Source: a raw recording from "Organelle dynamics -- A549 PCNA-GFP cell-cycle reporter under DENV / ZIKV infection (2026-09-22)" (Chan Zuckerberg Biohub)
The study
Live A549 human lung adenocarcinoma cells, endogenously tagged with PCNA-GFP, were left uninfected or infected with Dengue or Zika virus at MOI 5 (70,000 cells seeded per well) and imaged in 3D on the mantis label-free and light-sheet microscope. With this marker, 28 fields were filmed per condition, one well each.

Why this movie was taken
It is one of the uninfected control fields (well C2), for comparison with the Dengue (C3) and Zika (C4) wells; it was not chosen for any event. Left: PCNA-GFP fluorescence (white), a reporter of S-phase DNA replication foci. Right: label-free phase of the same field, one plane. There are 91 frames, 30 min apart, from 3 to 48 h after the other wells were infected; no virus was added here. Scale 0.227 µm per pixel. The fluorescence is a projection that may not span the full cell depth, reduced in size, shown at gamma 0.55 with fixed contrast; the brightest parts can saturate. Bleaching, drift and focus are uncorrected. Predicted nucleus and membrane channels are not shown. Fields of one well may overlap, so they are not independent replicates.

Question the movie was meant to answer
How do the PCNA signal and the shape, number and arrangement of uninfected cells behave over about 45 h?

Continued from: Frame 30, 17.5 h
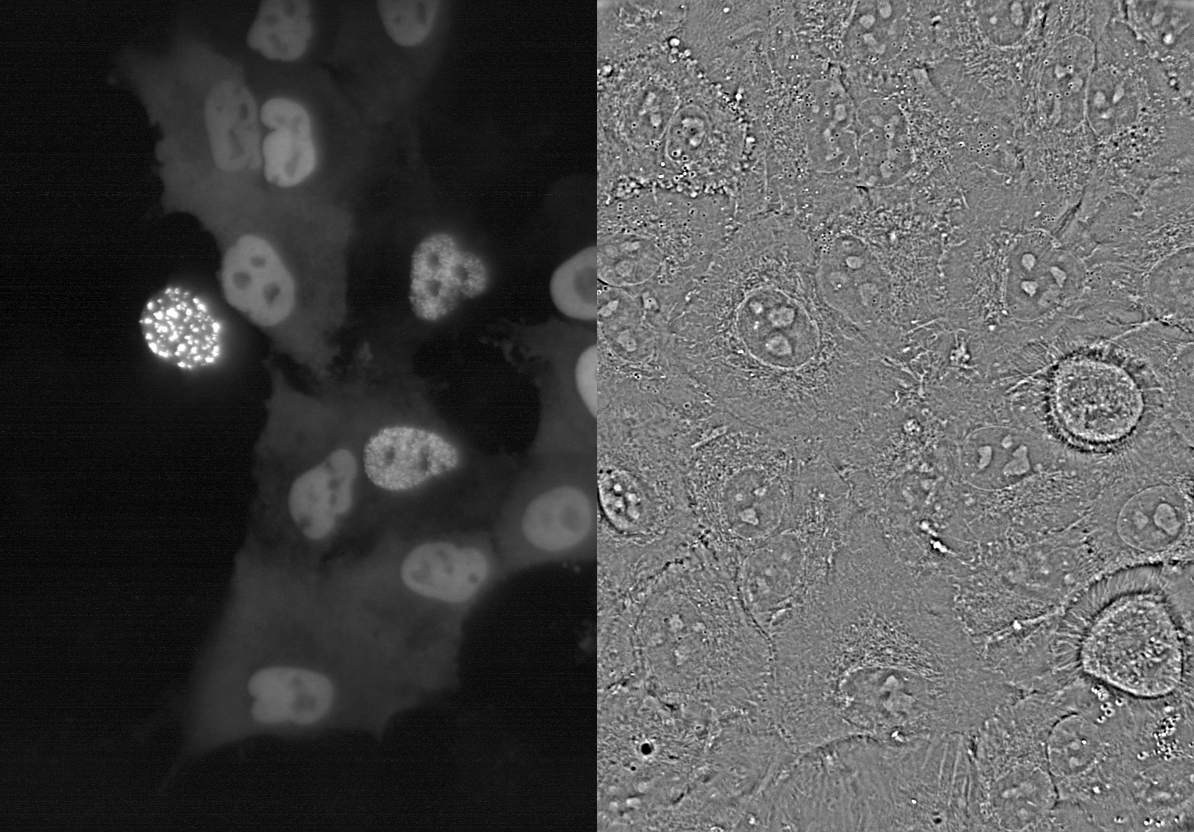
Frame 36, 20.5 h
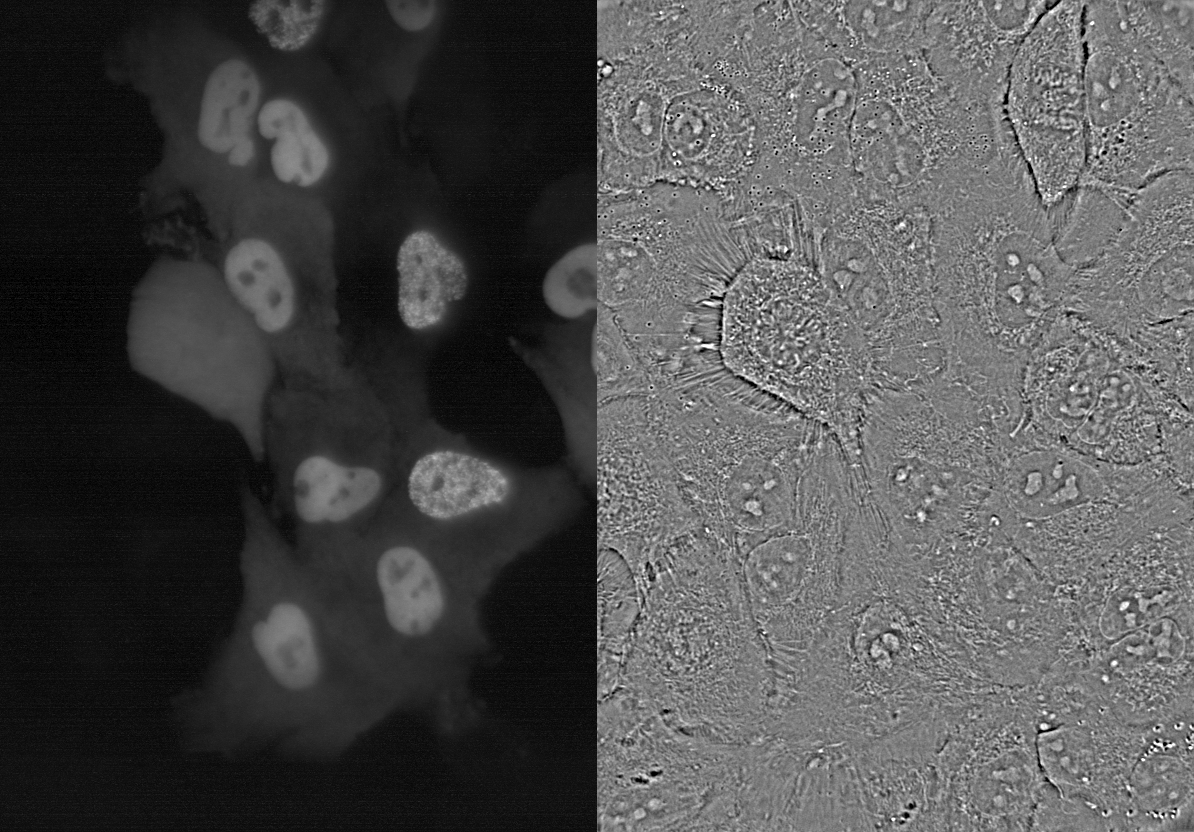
The slow left cell has finished replicating its DNA and is entering mitosis. Its packed PCNA foci gave way by 18.0 h to a smooth nucleus with a few edge spots, nearly gone by 18.5 h, so most clamps unloaded within 30 min. S phase lasted at least 14.5 h. PCNA stayed nuclear until 20.0 h, then filled a contracting body on retraction fibres by 20.5 h, best explained by nuclear envelope breakdown. G2 thus took about 2 to 2.5 h, so slow S phase did not lead to a long G2 or arrest.

A nucleus at the top gained foci by 18.5 h, probably entering S; it may be a daughter of the uppermost cell. The central cell's daughters keep replicating, with brighter foci in the lower one. The pair second from the top remains diffuse about 12 h after cleavage, so G1 length probably varies widely. One daughter of the lowest cell migrated out at the right edge by about 19.0 h; the other, and the two daughters of the neighbour that divided by 14.0 h, are the three lower nuclei still diffuse.

Both rounded PCNA-dim cells blebbed, then flattened into paired nuclei, supporting division. Another at the upper right is contracting without a clear nuclear outline, probably entering mitosis.

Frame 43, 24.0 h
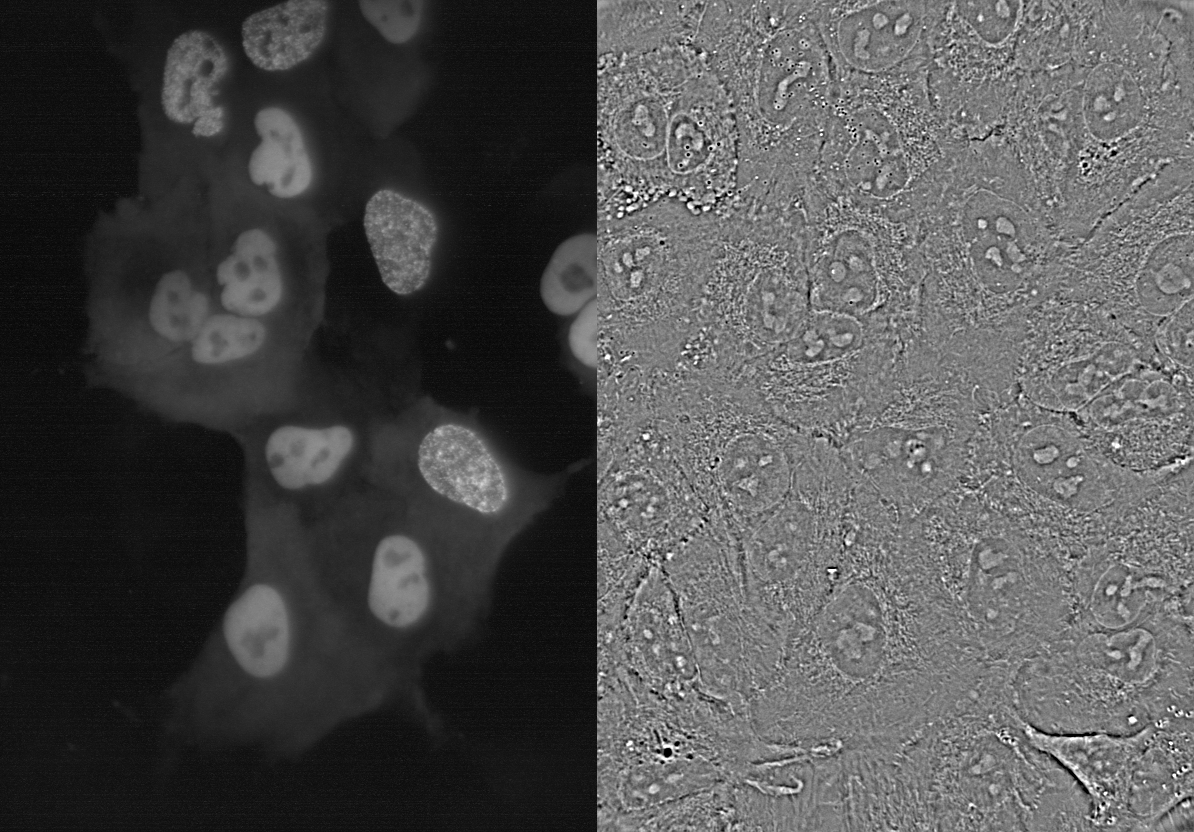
The slow left cell has completed mitosis, and its daughters are rebuilding nuclei as they enter G1. It divided into two blebbing daughters by 21.5 h, with PCNA still mostly cytoplasmic. From 22.0 to 24.0 h the nuclei enlarged, brightened and regained nucleoli, consistent with continuing import, although a cytoplasmic pool remains.

The left nucleus of the pair second from the top has probably entered S phase, about 14 h after cleavage. It dimmed at 21.0-21.5 h as its cytoplasm brightened, then showed foci by 22.0 h. A transient envelope leak in this lobed nucleus could explain the dimming. Persistent, widespread foci through 24.0 h favour replication over repair. Its partner stays diffuse; nuclei sharing cytoplasm usually enter S together, so this favours separate daughters over furrow regression.

The central cell's daughters are still replicating, the lower one after about 10 h. The lowest cell's remaining daughter and the neighbour's two daughters stay diffuse, about 11.5 and 10 h after cleavage. The upper-right PCNA-dim cell and two at the left rounded, blebbed and flattened within about an hour, consistent with division.

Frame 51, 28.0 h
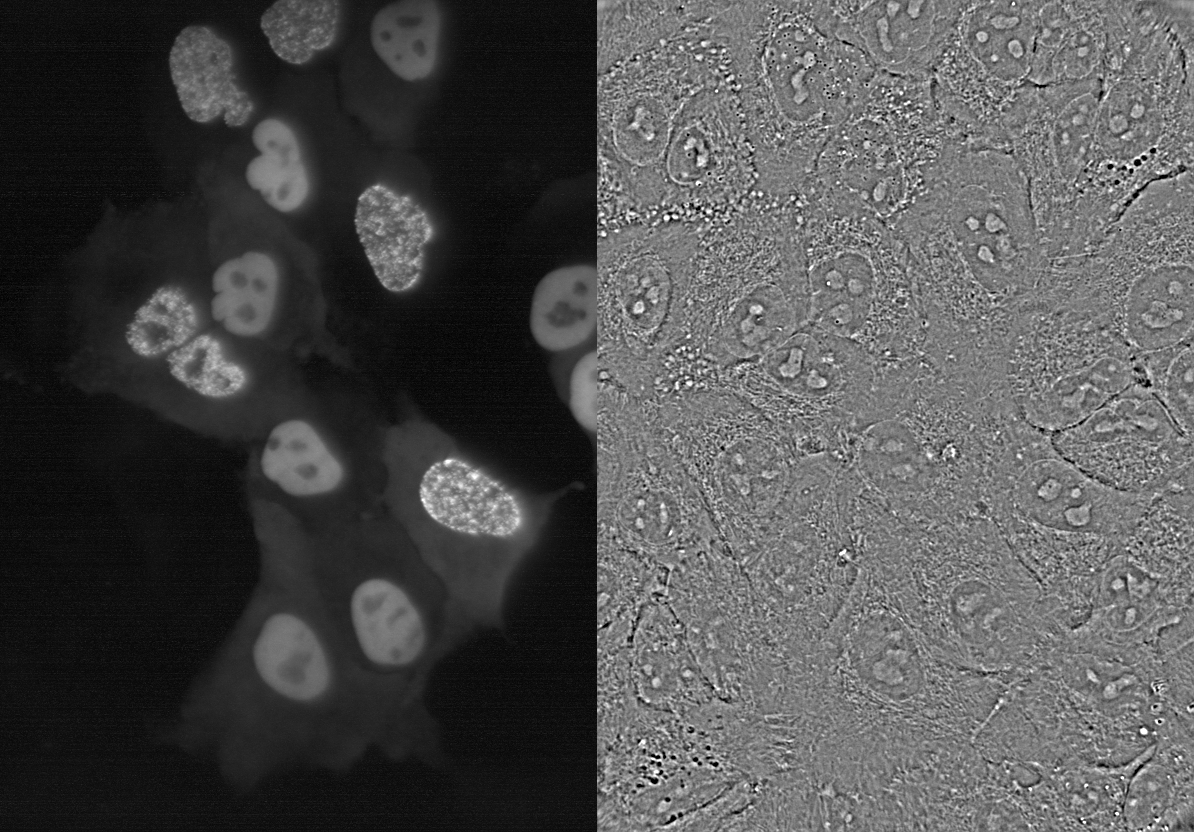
The slow left cell's daughters have entered S phase almost together. Of the three clustered nuclei, the two still dim from mitotic exit switched: the lower was mottled by 26.0 h and full of PCNA foci by 26.5 h, while its partner turned granular by 26.5 h and had distinct foci by 27.5 h. Their shared surroundings lost cytoplasmic PCNA as both nuclei brightened, suggesting that continued import and clamp loading retained the pool on DNA. Their G1 lasted about 4.5 to 5.5 h, so the mother's long S phase did not delay the next cycle. The third nucleus of the cluster stays diffuse, as it has in every frame since 3.0 h.

The central cell's daughters still replicate after about 14 h, with coarser, brighter foci and, in the lower one, bright edge sites, consistent with progress toward late S. Slow S phase is therefore not unique to the left cell. The lowest cell's remaining daughter and the neighbour's two daughters are still diffuse 15.5 and 14 h after cleavage, consistent with prolonged G1 or quiescence. No PCNA-bright cell divided.

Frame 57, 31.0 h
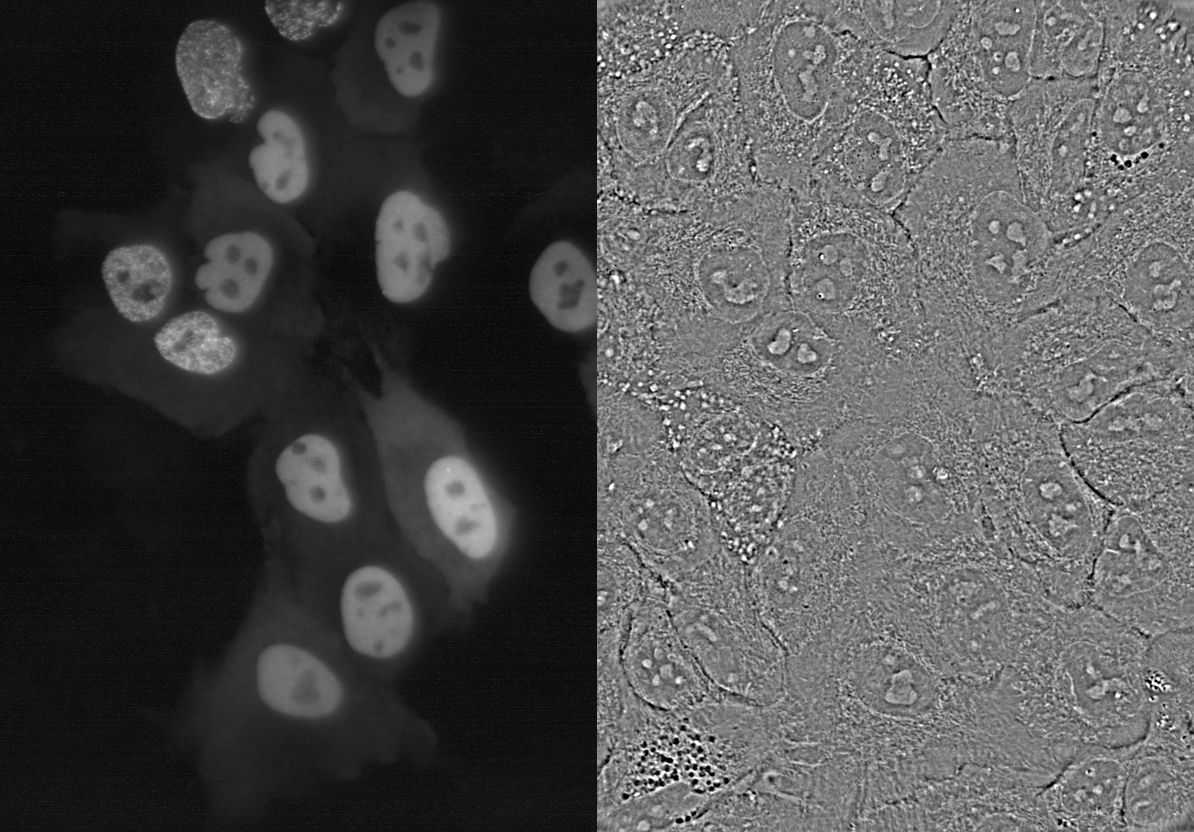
The central cell's daughters have finished replicating their DNA and probably entered G2. From 29.0 h their PCNA gathered into fewer, larger, rounder foci, a late-S pattern. In the lower daughter the nucleoplasm between foci brightened by 30.0 h, and only specks remained by 30.5 h. Its sister kept scattered small foci at 30.5 h and was smooth by 31.0 h. This fits clamp unloading into a diffuse nuclear pool as the last forks terminate. S phase lasted about 16 to 17 h in both, with most of the coarsening in the last 1.5 h. Their small offset at S entry persisted at exit, suggesting a shared slow pace.

The slow left cell's daughters and the two top nuclei still replicate; the lowest cell's remaining daughter and the neighbour's two stay diffuse 18.5 and 17 h after cleavage.

A PCNA-dim cell rounded by 29.5 h, became two blebbing daughters by 30.0 h, then flattened. Its faint glow when rounded hints at low PCNA-GFP rather than none, although autofluorescence is possible. Another dim cell at the lower left, with scattered small round inclusions at 28.0 h, is packed with them by 31.0 h. Their contrast, opposite to the dense nucleoli, suggests fluid-filled vacuoles.

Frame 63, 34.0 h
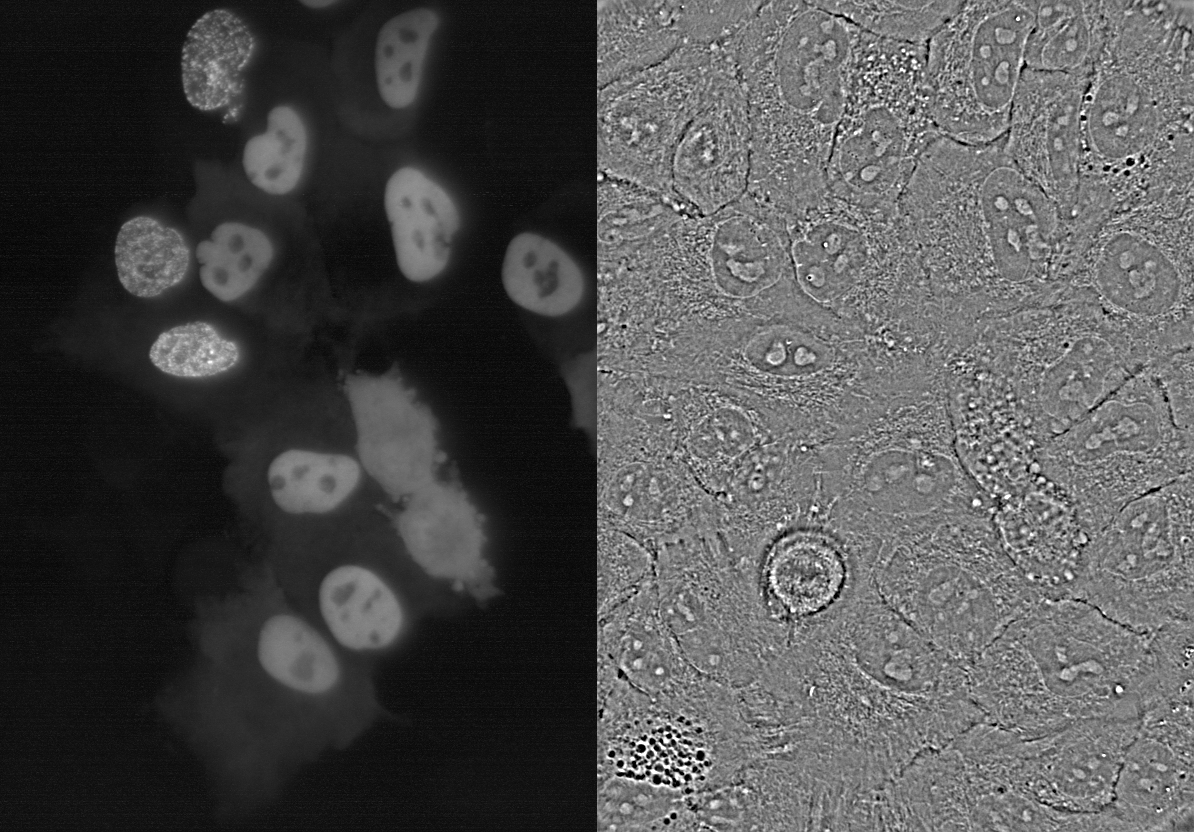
The central cell's lower daughter has divided, completing one cell cycle in view: about 25 h from its own birth by 8.5 h to cleavage by 33.5 h. At 32.5 h PCNA was still nuclear, but the nucleoli were blurring and the cell had drawn in around its long process, consistent with prophase. By 33.0 h the envelope had evidently broken down, since PCNA filled a round body crossed by a faint dark bar, probably aligned chromosomes excluding it. Two blebbing daughters followed by 33.5 h and are respreading at 34.0 h with faint PCNA build-up in re-forming nuclei. G2 took about 2 h, so S phase, at about 16 h, dominated this cycle. Its sister remains in interphase, so their timing is diverging in G2.

The slow left cell's daughters still replicate, the lower with brighter foci by 34.0 h, suggesting progress through S. The lowest cell's remaining daughter and the neighbour's two stay diffuse 21.5 and 20 h after cleavage, favouring quiescence or a very long G1. A PCNA-dim cell has just rounded, probably for mitosis.

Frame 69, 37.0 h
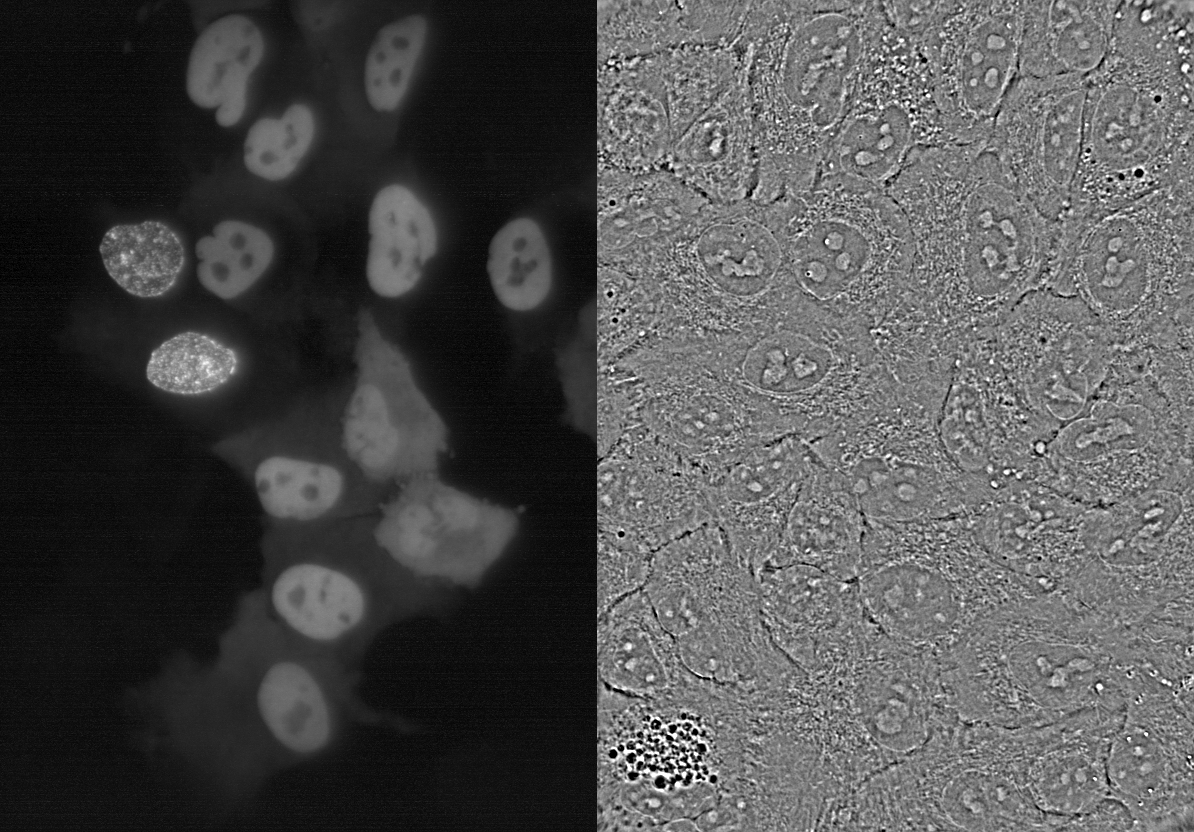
The left nucleus of the pair second from the top has probably finished replicating its DNA and entered G2. Its PCNA foci clustered into fewer, brighter sites by 35.0-35.5 h, a late-S pattern, then dropped to a few spots at 36.0 h and were gone by 36.5 h as the clamp became diffuse. If this is the lobed nucleus that started by 22.0 h, S phase lasted about 14 h. Its partner stays diffuse about 29 h after cleavage.

The newest daughters have lost their blebs and spread, and their nuclei show nucleoli by 36.0 h but are deeply lobed. PCNA was barely concentrated in them at 35.0 h, 1.5 h after cleavage, and stands out only from 36.5 h, suggesting slower import or nuclear retention than in earlier daughters. Faulty nuclear reassembly after mitosis could explain both lobing and delay, but this is a guess. The mother's sister remains undivided, about 6 h into apparent G2 against 2 h.

The slow left cell's daughters keep replicating, with coarser foci in the upper. The rounded PCNA-dim cell divided by 34.5 h and its daughters flattened; another at the upper left contracted, blebbed and respread, without a division I can confirm.

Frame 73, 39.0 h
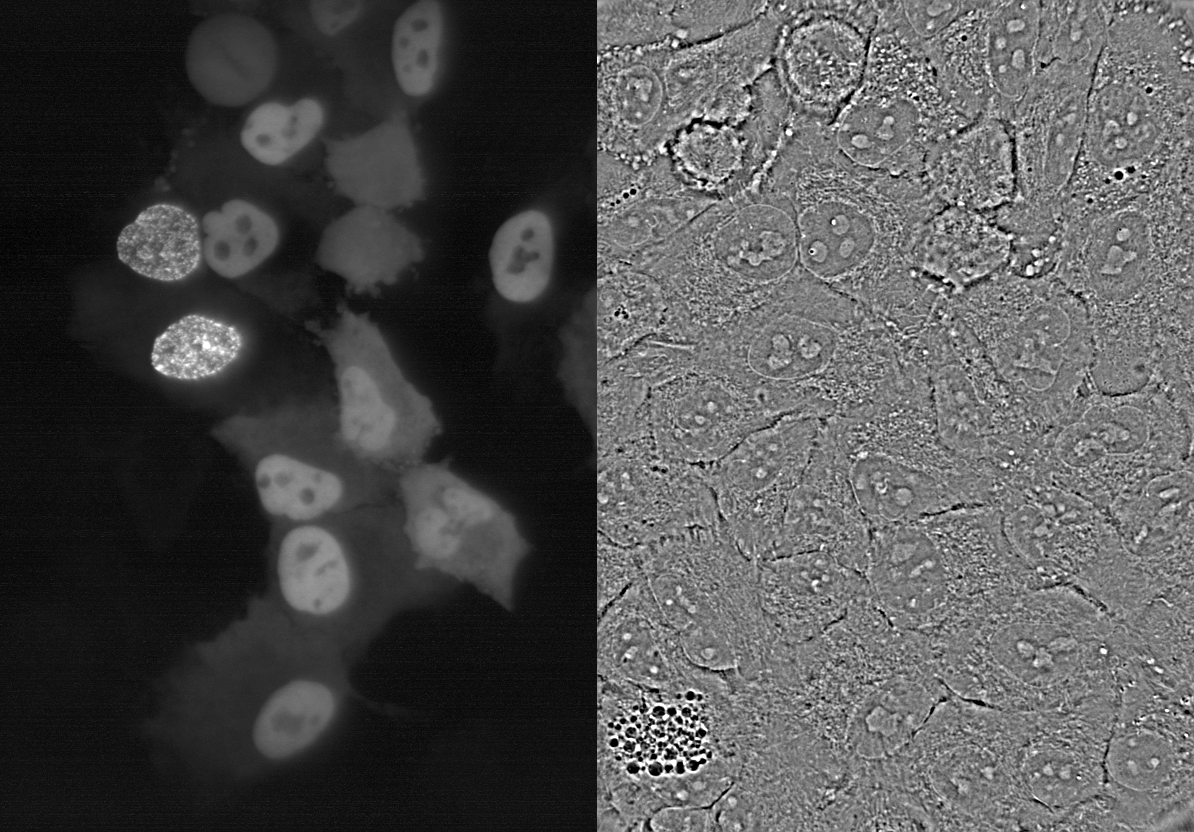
The central cell's other daughter has divided, completing its cycle in about 30.5 h against 25 h for its sister. PCNA was still nuclear at 37.5 h, filled a contracting body by 38.0 h as the envelope broke down, and at 38.5 h surrounded a dark bar, probably the metaphase plate. Two blebbing daughters followed by 39.0 h. S phases were similar, so most of the difference arose in G2: about 6.5 to 7 h here against 2 h.

The lobed top nucleus kept PCNA until 38.5 h, though its nucleoli were fading. By 39.0 h the cell is round with a dark bar, putting G2 near 2 to 2.5 h. Its partner stays intact in interphase, strong evidence against furrow regression, since nuclei sharing cytoplasm normally enter mitosis together.

The slow left cell's daughters still replicate after about 12 h, with larger, brighter foci in the lower one, suggesting later S. The lowest cell's remaining daughter and the neighbour's two daughters stay diffuse. The PCNA-dim upper-left cell rounded at 38.5 h and is now blebbing, probably dividing.

